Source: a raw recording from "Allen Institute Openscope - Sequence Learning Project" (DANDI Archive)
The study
Head-fixed mice on a running wheel passively watch three 2 s natural movie clips (A, B, C) while a multi-plane two-photon microscope images four visual cortical areas at two depths each. Random-order sessions come before and after training on the fixed sequence A-B-C. The collection was made to ask whether cortical neurons come to predict a learned sequence, and whether this is common to several areas.

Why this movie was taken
It is one excerpt of many, not chosen for its content, 9 min into a random-order session with no earlier training on record. Awake male mouse 695164, 136 days old, Cux2-CreERT2;Camk2a-tTA;Ai93 (GCaMP6f in upper-layer excitatory neurons; brighter when a cell fires). Lateromedial visual cortex (LM), 183 µm deep. Left: fluorescence, fixed contrast. Right: same field as dF/F against each pixel's median in this clip, 0% black to +56% white, so decreases are not shown; flickering speckle is noise. 142 frames over 59.32 s, about 0.42 s apart, each averaging 4 raw frames; pixels 1.21 µm; motion-corrected, cropped, shrunk and smoothed. Stimuli follow back to back every 2 s; grey-screen onsets: 0.8, 12.8, 14.8, 16.8, 20.8, 26.9, 32.9, 54.9 s; clips otherwise. Recorded running speed is 0 cm/s throughout.

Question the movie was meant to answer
Which cells, if any, change brightness, when, and is there any relation to the clips or grey screen?

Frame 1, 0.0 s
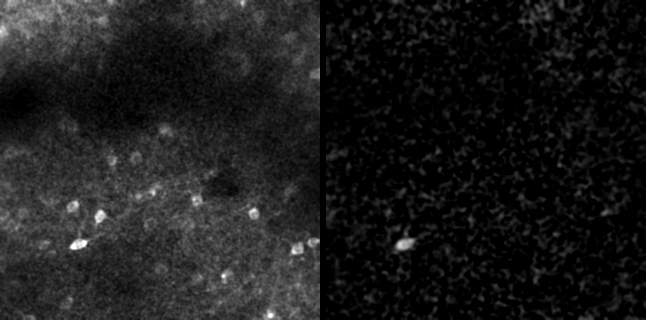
The cells here are upper-layer excitatory neurons in LM, a higher visual area that receives strong input from primary visual cortex. When such a neuron fires, calcium enters through voltage-gated channels and binds GCaMP6f, which brightens within tens to hundreds of milliseconds and fades over several hundred, so each frame reports recent spiking rather than single spikes. Layer 2/3 firing is typically sparse and selective for particular image features. The session asks which neurons respond to the clips or grey screens before any sequence has been trained, providing a baseline for later prediction-like activity.

About a dozen somata stand out from the diffuse neuropil, several as rings because the indicator is mostly kept out of the nucleus. The broad dark band is probably the shadow of a surface vessel, so silence there would mean little. One neuron, an elongated soma, is clearly active: its calcium is well above its own median, and a short stub beside it may be a proximal dendrite. Other bright somata show little or no rise, so their resting brightness probably reflects indicator level or baseline calcium. A clip is playing and the mouse is still, but one frame cannot show whether this event is beginning, ending or stimulus-driven.

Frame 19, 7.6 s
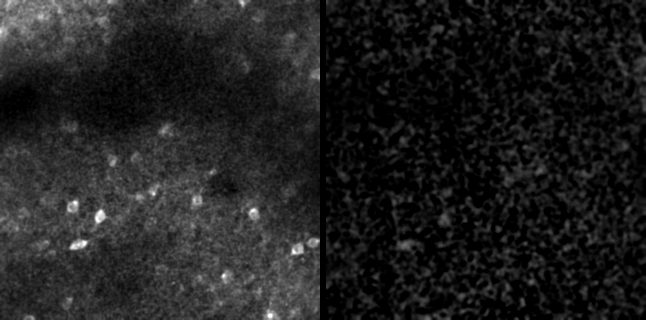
The elongated neuron fires in two spells during clip C, and two edge neurons fire just before it. Its soma climbed further to 0.4 s, so the opening signal was a burst still building late in the previous C. It was at its median by 1.3 s, in grey, and stayed there through clip B. At 5.0 s, about 0.2 s into the next C, the soma passed the display ceiling and several dendrites lit up, supporting the reading of the stub as a dendrite. Backpropagating spikes probably opened dendritic calcium channels. At 5.9 and 6.3 s the dendrites were dark and the soma still bright, as expected of thin processes. At 6.7 s the soma rose again and the dendrites relit faintly. Decay cannot relight them, so it fired anew about 1.9 s into C. A residue remained at 7.6 s.

A tissue-edge neuron with its own process was already above the ceiling at 4.6 s, late in clip B, and stayed so to 5.5 s. Another neuron, cut by the edge beyond the vessel shadow, flashed at 4.6 s. Clip C cannot have triggered either.

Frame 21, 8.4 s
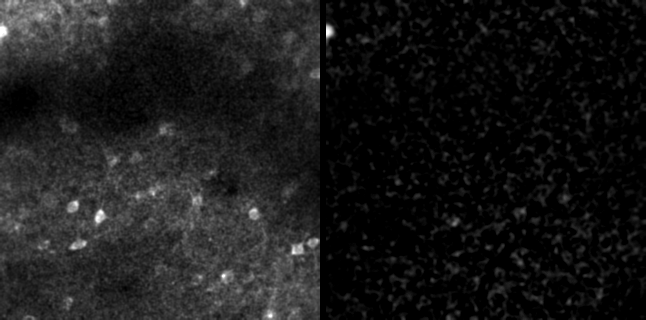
The neuron cut by the edge beyond the vessel shadow has fired, as it did at 4.6 s. Its soma was near its median at 7.6 and 8.0 s and near or above the display ceiling by 8.4 s. So large a rise within one frame interval suggests several spikes, with calcium entering much faster than it is cleared. Other labelled somata kept their place, outline and brightness, so movement through focus is unlikely. The crop cuts this cell, so its dendrites cannot be judged.

The elongated neuron finished recovering, its faint residual calcium gone by 8.4 s as pumps and buffers presumably cleared the last of it.

Clip B began near 6.8 s, so this burst came about 1.6 s in. The flash at 4.6 s came about 1.8 s into the previous B. Two bursts late in the same clip fit tuning to an image feature near its end, though two cases could still be coincidence. The other somata show only noise-level changes, in line with sparse firing.

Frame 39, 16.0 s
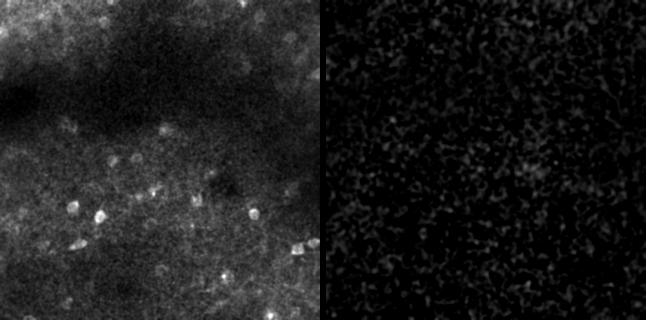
Neurons fire in turn around clip changes until grey, when none shows a clear new somatic event. At 8.8 s, as one clip B gave way to another, the tissue-edge and elongated neurons both burst and the edge neuron beyond the shadow was still up. That edge neuron was quiet at 9.3 and 9.7 s, then passed the display ceiling at 10.5 s, about 1.7 s into B. The tissue-edge neuron began to rise then and was saturated at 10.9 s, so its burst started before clip C began near 10.8 s. It has now fired at the end of all three B presentations, which favours tuning to a late feature of B.

The elongated neuron rose by about 45% at 11.4 s, 0.6 s into C, and weakly again at 12.2 s, as it did early and late in the previous C. Its burst at 8.8 s shows that C is not its only trigger.

Grey began at 12.8 s. After a residue in the elongated soma at 13.0 s, these neurons stayed near their medians to 16.0 s. Loss of visual drive would explain this, though firing is sparse and gaps also occur during clips.

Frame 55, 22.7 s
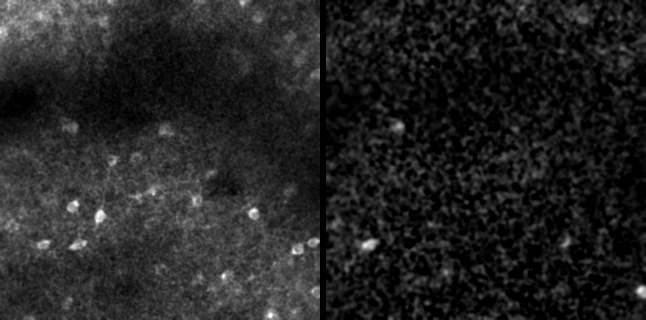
The network stays quiet through the long grey period, fires late in the next clip, and fires a little in the grey after it. No soma rose clearly at 17.2 or 18.1 s, and the first second of clip A, from 18.8 s, brought only weak, scattered rises. At 20.6 s, about 1.8 s into A, a neuron bordering the vessel shadow passed the display ceiling with calcium raised along processes, consistent with burst spikes invading dendrites. The soma was still bright at 21.0 s and only a trace remained by 21.5 s.

Near the end of grey, a neuron cut by the field edge rose at 22.3 s and further at 22.7 s. Two others joined at 22.7 s: a soma among the deeper-lit tissue, and one beside the shadow-border neuron. A two-frame rise before the next clip points to firing in grey rather than a visual response. The diffuse neuropil also brightened by about a tenth, while labelled cells kept their position and sharpness. Shared spontaneous input fits that better than a focus change.

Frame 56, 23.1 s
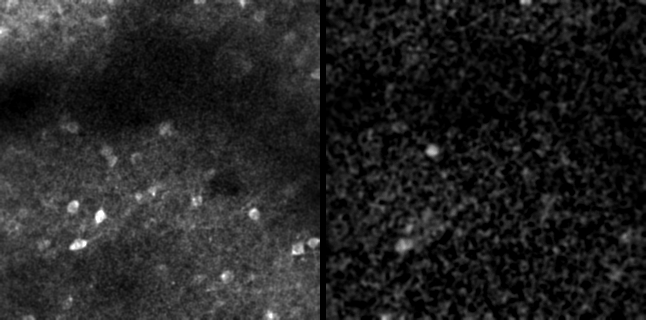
The set of active neurons turns over as clip C begins, while diffuse neuropil stays raised by nearly a tenth. The three somata up at 22.7 s are at or close to baseline by 23.1 s. Their rises were moderate, about 40% at most, and GCaMP6f can fade that fast after a few spikes. Labelled cells keep their place and sharpness, so tissue moving through focus is an unlikely cause. The diffuse rise began in grey and spans the clip change, which suggests shared ongoing input more than a response to the clip.

A compact soma below the vessel shadow, barely distinguishable before, now stands well above its median. The elongated neuron is up by about a third, with faint signal in its dendrites. Clip C began about 0.2 s ago, and this neuron also rose within 0.6 s of the two previous C onsets, at 5.0 and 11.4 s. Onset-driven spiking is therefore likely here, although the smaller size suggests fewer spikes than at 5.0 s.

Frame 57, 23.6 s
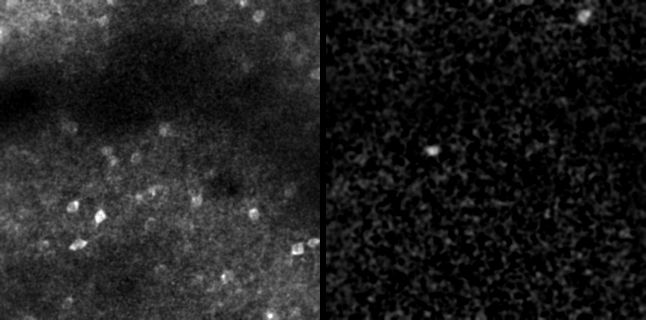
The compact soma below the vessel shadow keeps its calcium well above its median for a second frame, at almost the same level. Without continued or repeated spikes, GCaMP6f would usually have dimmed noticeably over 0.4 s, so the neuron probably kept firing into clip C, now about 0.7 s old.

A second neuron, on the far side of the vessel shadow, has newly risen. Its soma was faint at 23.1 s and now stands out in raw fluorescence as well as dF/F, while steadily labelled cells look unchanged, so spiking within this interval is likely.

The elongated soma and the faint signal in its dendrites are back near baseline. A few spikes would fade this fast, with soma and dendrites falling together, and would fit a weak response to the start of C. The diffuse neuropil signal is also receding.

Different onset times would fit tuning to different moments of the clip. For the compact soma and the newly risen one, however, no earlier C evoked a clear rise, so spontaneous firing remains possible.

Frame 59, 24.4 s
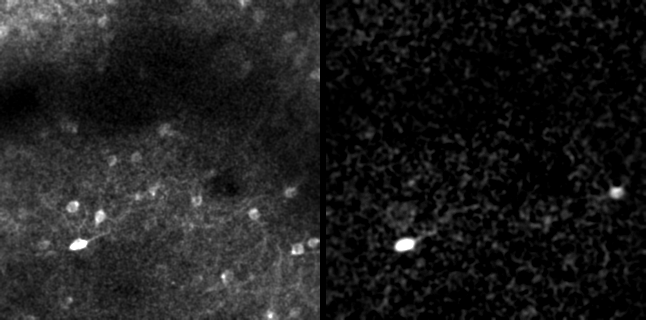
The elongated neuron has fired another strong burst, this time late in clip C. Its soma was at baseline at 24.0 s and is above the display ceiling at 24.4 s, with calcium also raised along a dendrite. That pairing, as at 5.0 s, points to burst spikes backpropagating from the soma. Labelled cells keep their position and outline, so movement through focus is unlikely. A second soma near the tissue edge is also up by about 40%.

The compact soma lost its signal by 24.0 s. The neuron across the vessel shadow was still up then and is at baseline now, as expected for GCaMP6f once spiking stops.

This clip is about 1.5 s old. The elongated neuron was also active late in the earlier C presentations, at 0.4 and 6.7 s and weakly at 12.2 s, besides rising soon after each C onset seen so far. Two response times within one clip would fit a neuron tuned to a feature that recurs in it. In other visual areas, single neurons commonly respond to several separate segments of a movie (PMC10619982).

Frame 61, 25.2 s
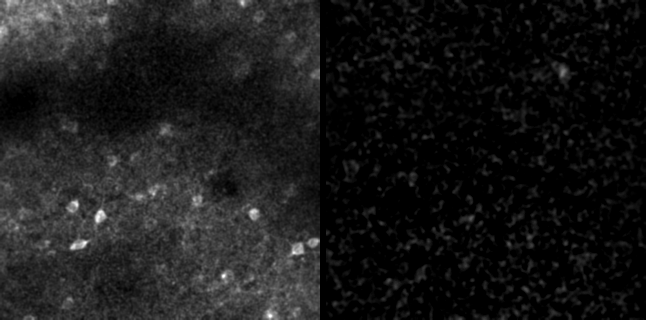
The elongated neuron's calcium clears quickly after its burst, which was probably brief. Its soma fell from above the display ceiling to a faint residue within one frame interval and was close to baseline by 25.2 s, whereas after the 5.0 s burst it was still bright more than a second later. GCaMP6f can fade this fast after a few spikes, and the earlier event probably involved more, or longer, firing. The dendrite's signal was gone by 24.8 s.

The second soma near the tissue edge lost most of its rise in one step. Labelled structure elsewhere stayed in place and in focus, so a short burst that ended is likelier than movement.

Clip A began near 24.9 s, yet no neuron shows a strong response 0.3 s later, and the elongated neuron, which rose soon after each C onset seen so far, does not rise here. A weak rise inside the vessel shadow at 25.2 s could be a dim soma responding, though dF/F is less reliable there.

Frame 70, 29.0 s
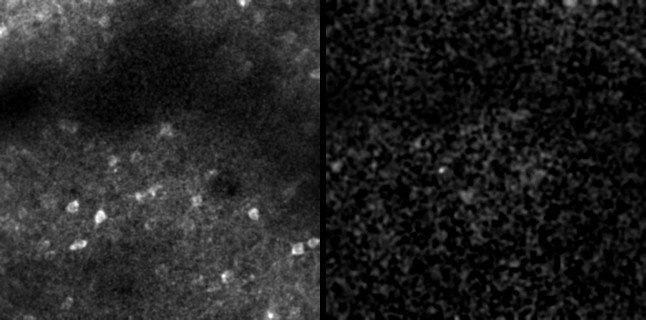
Firing in this network does not require a clip. At 27.8 s, about 0.9 s into grey, a neuron at the far border of the vessel shadow has burst above the display ceiling, having been near its median at 26.9 s. Two smaller signals in line with it rise in the same frame and could be its dendrite or neighbouring cells. Other cells stay unchanged and speckle low, so a focus shift is unlikely. Spontaneous drive or a delayed response to the grey transition could explain it. Calcium was still raised at 28.2 s and had cleared by 28.6 s, so the burst was brief.

Earlier, about 0.8 s into clip A at 25.7 s, several somata rose moderately together, including one beyond the shadow and one in the deeper-lit tissue. The weak signal inside the shadow persisted to that frame, which supports a real response. A neighbouring soma beyond the shadow was up at 26.1 and 26.5 s.

At 29.0 s diffuse signal is about 8% higher across the tissue as a new clip A begins. Labelled cells stay sharp, so shared neuropil input fits best, though little time has passed for a visual response.

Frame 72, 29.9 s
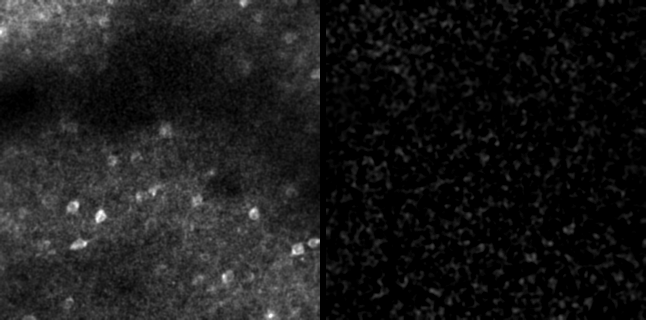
The imaged neurons stay quiet through the first second of this clip A. No soma rises strongly at 29.4 or 29.9 s, although this covers the delay at which visual input should reach LM, so clip onset alone does not reliably drive these cells. Selective upper-layer neurons may simply find no preferred feature here. Isolated spikes could also go undetected. In this same mouse line, cell-attached recordings show that fewer than half of single-spike events are detected even at high magnification (PMC8060029).

The diffuse signal at 29.0 s was halved by 29.4 s and gone by 29.9 s, while the labelled somata stayed in place and equally sharp. A brief shared input that faded as calcium cleared therefore fits better than a focus change. It could have been a short response to the start of the clip or ongoing network input, and one event cannot separate them. A point of signal much smaller than a soma also vanished within one frame interval. It could be a fine process, but is too brief to call activity.

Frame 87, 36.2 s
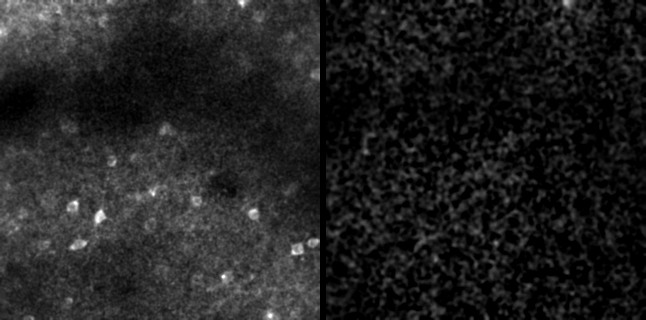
The elongated neuron bursts again as clip C begins, driving its soma above the display ceiling at 31.1 and 31.6 s. Calcium fills at least three dendrites at 31.1 s, consistent with spikes backpropagating widely. It was quiet at 30.7 s and C began near 30.9 s, so onset drive is likely. It has now risen within 0.6 s of every C onset seen, at 5.0, 11.4, 23.1 and 31.1 s, but did not at either A onset. By 32.0 s its dendrites had cleared and the soma was near baseline. It rose weakly at 32.8 s, late in C, where it has also fired before. A neighbouring round soma was raised at 32.0 s and more strongly at 32.4 s.

No soma rose clearly at 34.1 s, in grey. During clip B, from 34.9 s, diffuse signal rose by about 6% at 35.3 s and 8% at 36.2 s. Labelled somata stay in place and focus, so shared neuropil activity is likely. A neuron cut by the edge beyond the shadow also rose. It is not the one active at 8.4 s but one that was up at 29.0 s, again with the diffuse signal.

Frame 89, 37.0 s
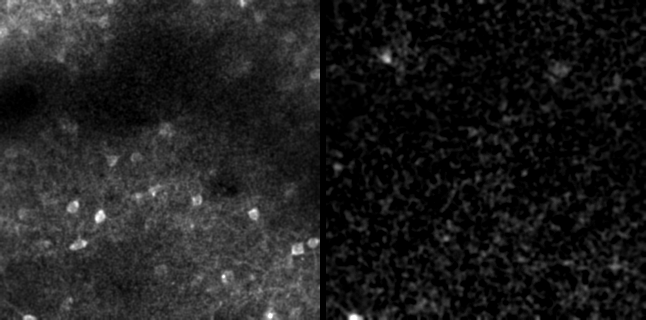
Two neurons at opposite sides of the field fire nearly together around a clip change. The tissue-edge neuron reaches the display ceiling at 37.0 s from near baseline at 36.6 s, and a soma beyond the vessel shadow rises well above its median with faint signal around it, perhaps from its proximal dendrites. Clip A is only about 0.1 s old, so the spiking probably began late in the preceding B. The tissue-edge neuron also burst at 4.6, 8.8 and 10.9 s, each time at the end of clip B, and nowhere else so far. Four of four presentations make tuning to a late feature of B likely. The edge neuron beyond the shadow fired late in the earlier three but stays silent this time, so responses vary between repeats.

The edge-cut neuron active at 36.2 s was near baseline by 36.6 s, so that event was brief. The diffuse signal halved by then and stays slightly raised, a transient shared input rather than steady growth through the clip. A weak rise inside the shadow at 37.0 s is uncertain.

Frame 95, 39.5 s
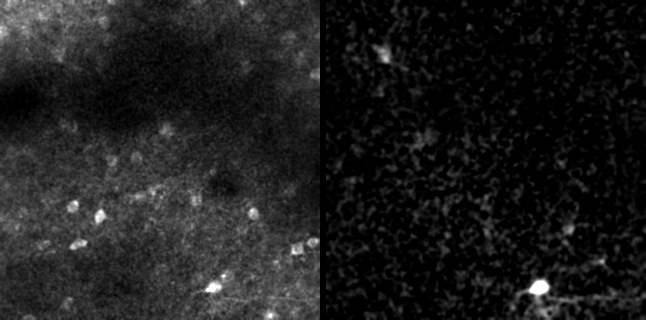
A neuron not seen to fire so strongly before bursts in the deeper-lit tissue. This round soma, about 170 µm from the elongated neuron, is at its median at 39.1 s, then far above the display ceiling at 39.5 s and newly bright in raw fluorescence. A long thin process and shorter branches beside it are also raised, probably dendrites or an axon filled with calcium as spikes spread from the soma. The elongated neuron itself stays at its median. Clip A began near 38.9 s and the round soma was still quiet 0.2 s later, so the burst began during the clip. Visual drive is plausible, and the cell was moderately up at 25.7 s in an earlier A, but the two As between evoked nothing clear, so spontaneous bursting also fits.

The tissue-edge neuron's calcium cleared by 37.4 s, so its event was brief. Beyond the vessel shadow, the soma active at 37.0 s faded and is raised again at 39.5 s, with a close neighbour up only at 38.3 s. A labelled cell at the tissue edge rose at 38.7 s, and two spots near the shadow's border at 39.1 s.

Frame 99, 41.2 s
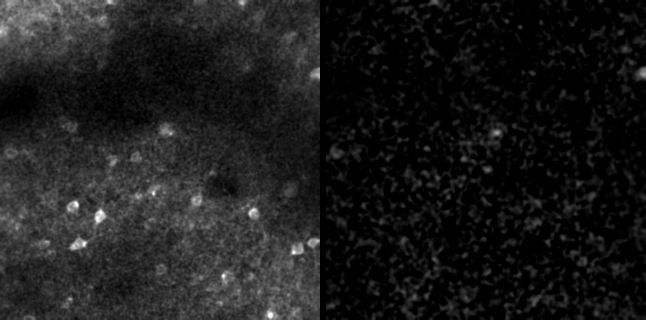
The round neuron in the deeper-lit tissue stops bursting and clears its calcium in steps. Its processes are dark by 40.0 s while the soma is still raised, the soma is fainter at 40.4 s and at baseline by 41.2 s. At rest this soma is dim in raw fluorescence, so steady brightness is a poor guide to which neurons fire.

Other cells rise one at a time, each for a single frame. The elongated neuron is up by about a third at 40.0 s, roughly 1.1 s into clip A, without clear dendrites. This suggests a few spikes and shows that its firing, although concentrated in clip C, is not confined to it. A round soma near the tissue edge rises at 40.8 s, near the end of A. A tiny spot at 40.4 s is too small to assign to a soma.

At 41.2 s, about 0.3 s into clip B, an edge-cut neuron near the far end of the shadow is up, a different cell from that active at 36.2 s. A soma bordering the shadow rises weakly. Visual drive is possible, but persistence is untested.

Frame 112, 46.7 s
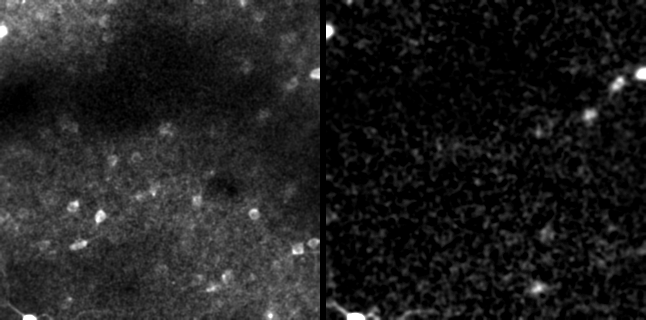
Neurons fire in groups near the end of each clip B, with quiet between, as at 43.8 s. In the first B the edge neuron beyond the vessel shadow was up at 42.1 and 42.5 s and the tissue-edge neuron modestly at 42.9 s, as the clip changed. Two other somata rose early in the next B, at 43.3 s. At 45.0 s, just after that B ended, both of these edge neurons and a round soma below the shadow are strongly raised, and a soma bordering the shadow weakly so. All had cleared by 45.9 s.

By 46.7 s, about 1.8 s into the third B, both edge neurons have fired anew. The tissue-edge neuron's calcium fills a process, consistent with a burst invading its dendrite. A third edge-cut neuron, near the far end of the shadow, also bursts, with two soma-sized signals in line with it. One of them rose without it at 36.6 s, so they are probably neighbours.

The tissue-edge neuron has now fired at the end of all seven B presentations and at no other time. Because it is rising before the clip changes, a late image feature explains it better than the change itself.

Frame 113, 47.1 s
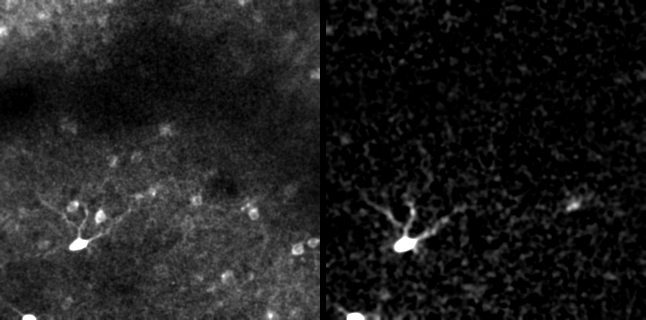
The elongated neuron bursts again, and its calcium fills three dendrites as well as the soma. It was at its median at 46.7 s and is above the display ceiling at 47.1 s, with the soma brightest and the branches dimmer, consistent with spikes backpropagating outward from the soma. Clip C began at about 46.9 s. The neuron has now risen within 0.6 s of all five C onsets in the movie so far, and at no A onset. A burst at the change between two Bs, at 8.8 s, is the one strong event outside C. Clip C therefore probably contains a feature that drives it almost at once, and the extra burst at 24.4 s came later in C, not in another clip.

The tissue-edge neuron stays above the ceiling, so it probably fired a longer or larger burst. The edge neuron beyond the shadow, the one near the shadow's far end and its two aligned neighbours have nearly returned to baseline, fitting brief bursts that ended together. Labelled cells keep their place and focus. A small soma beside a ring-shaped one also rises, perhaps with a few spikes.

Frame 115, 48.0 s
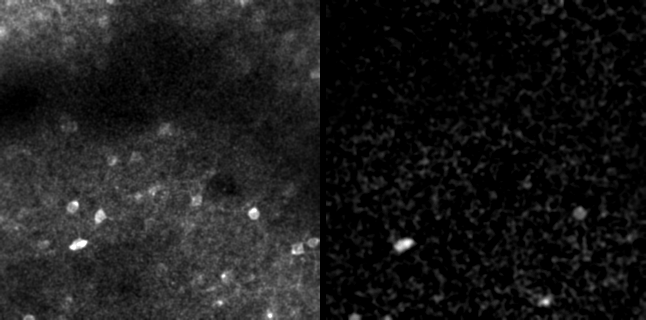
The elongated neuron is clearing the calcium from its burst, and no other cell fires as strongly. At 47.5 s its soma is still above the display ceiling, while its three dendrites have dimmed and can be followed only close to the soma. By 48.0 s the branches are dark and the soma has dropped below the ceiling but remains well raised. This outlasts the 24.4 s event and suggests more spikes or firing into the first few hundred milliseconds of clip C, though the ceiling hides whether calcium was already falling at 47.5 s. The tissue-edge neuron also declines, leaving only a faint residue.

At 48.0 s, about 1.1 s into the clip, a round, steadily labelled soma rises by about a fifth and a small spot near the tissue edge more strongly. A few spikes are possible. Labelled structure across the field keeps its place, with only a slight loss of contrast, so movement through focus is a weaker explanation but cannot be excluded for rises this small.

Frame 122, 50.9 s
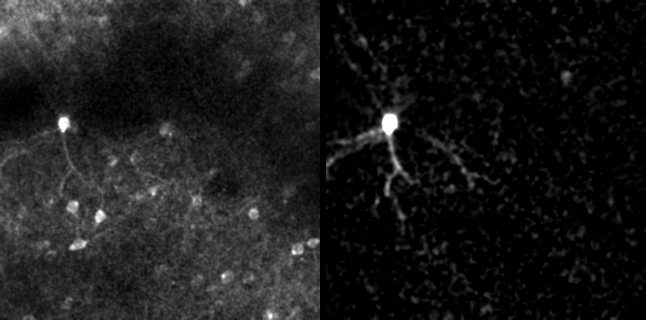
The neuron bordering the vessel shadow, which also burst at 20.6 s, fires the most extensive burst so far, recruiting in two steps. Near its median at 50.1 s, its soma rises moderately at 50.5 s with a faint process, then passes the display ceiling at 50.9 s, reaching about three times its resting fluorescence, as calcium fills branches on several sides, including a forking dendrite. Spikes probably backpropagated through much of its basal tree, opening dendritic calcium channels. One raised branch is not visibly joined to the soma. It probably leaves the focal plane between, though another cell's process is possible. The first rise came about 1.6 s into clip A and the peak as the clip changed, so firing began before the new clip. The 20.6 s burst also came late in A, which hints at a late feature, yet the four A presentations between evoked nothing comparable.

Earlier, the elongated neuron's calcium had cleared by 48.8 s. The edge-cut neuron near the shadow's far end was above the ceiling at 48.4 s, late in clip C, stayed strongly raised at 48.8 s, and was quiet by 49.6 s.

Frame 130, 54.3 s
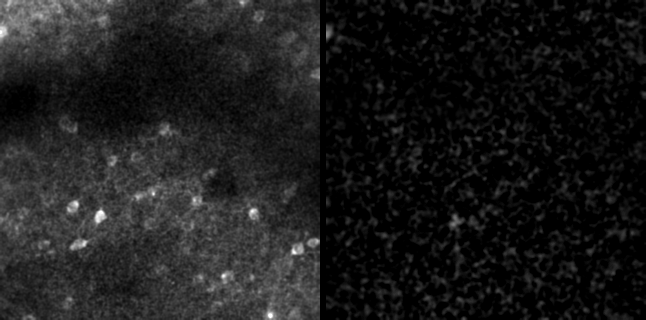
The neuron bordering the vessel shadow ends its burst, and its calcium clears first from the dendrites and then the soma. By 51.3 s the soma is still above the display ceiling, but only a faint proximal stub and one spot along a former branch remain. By 52.2 s only a trace is left in the soma, and it is at baseline by 52.6 s. This order fits faster clearance in thin processes, which hold less calcium for their membrane area.

The rest of the population fires sparsely. A neuron cut by the field edge rises briefly at 52.6 s. The tissue-edge neuron is strongly raised at 53.0 s, just as one clip B gives way to the next, and is quiet by 53.4 s. This is its eighth response at the end of eight B presentations, so its timing within B is very reliable although its size varies. The edge neuron beyond the shadow stayed silent at that B's end and is raised at 54.3 s, about 1.4 s into the next B. Nearly all its events fall late in B, so it is probably tuned to a similar part of the clip, less reliably.

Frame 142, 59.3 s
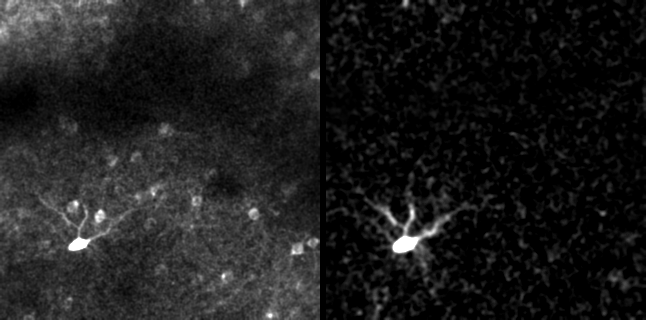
The elongated neuron stays silent through the last grey, then fires repeatedly across two presentations of clip C. It is at its median at 56.8 s. At 57.2 s, about 0.3 s into C, its soma is above the display ceiling and three dendrites are filled. They dim by 57.6 s, while the soma stays bright to 58.5 s, suggesting continued or renewed spikes late in the clip. The soma then falls almost to a third of that by 58.9 s. At 59.3 s, about 0.4 s into the next C, soma and branches fill strongly, which decay cannot do, so it fired anew. It has risen early in all seven C onsets of the movie and shows no clear event in grey. Visual drive by C is now well supported.

At 54.7 s, 1.8 s into clip B, the tissue-edge neuron, the edge neuron beyond the shadow and the one near the shadow's far end all burst. The first stays saturated into grey at 55.1 s. That is its ninth response in nine B presentations. Firing in grey continues elsewhere: a soma below the shadow, with a process, is strongly raised at 55.5 s, 0.6 s in, and still up at 56.0 s.

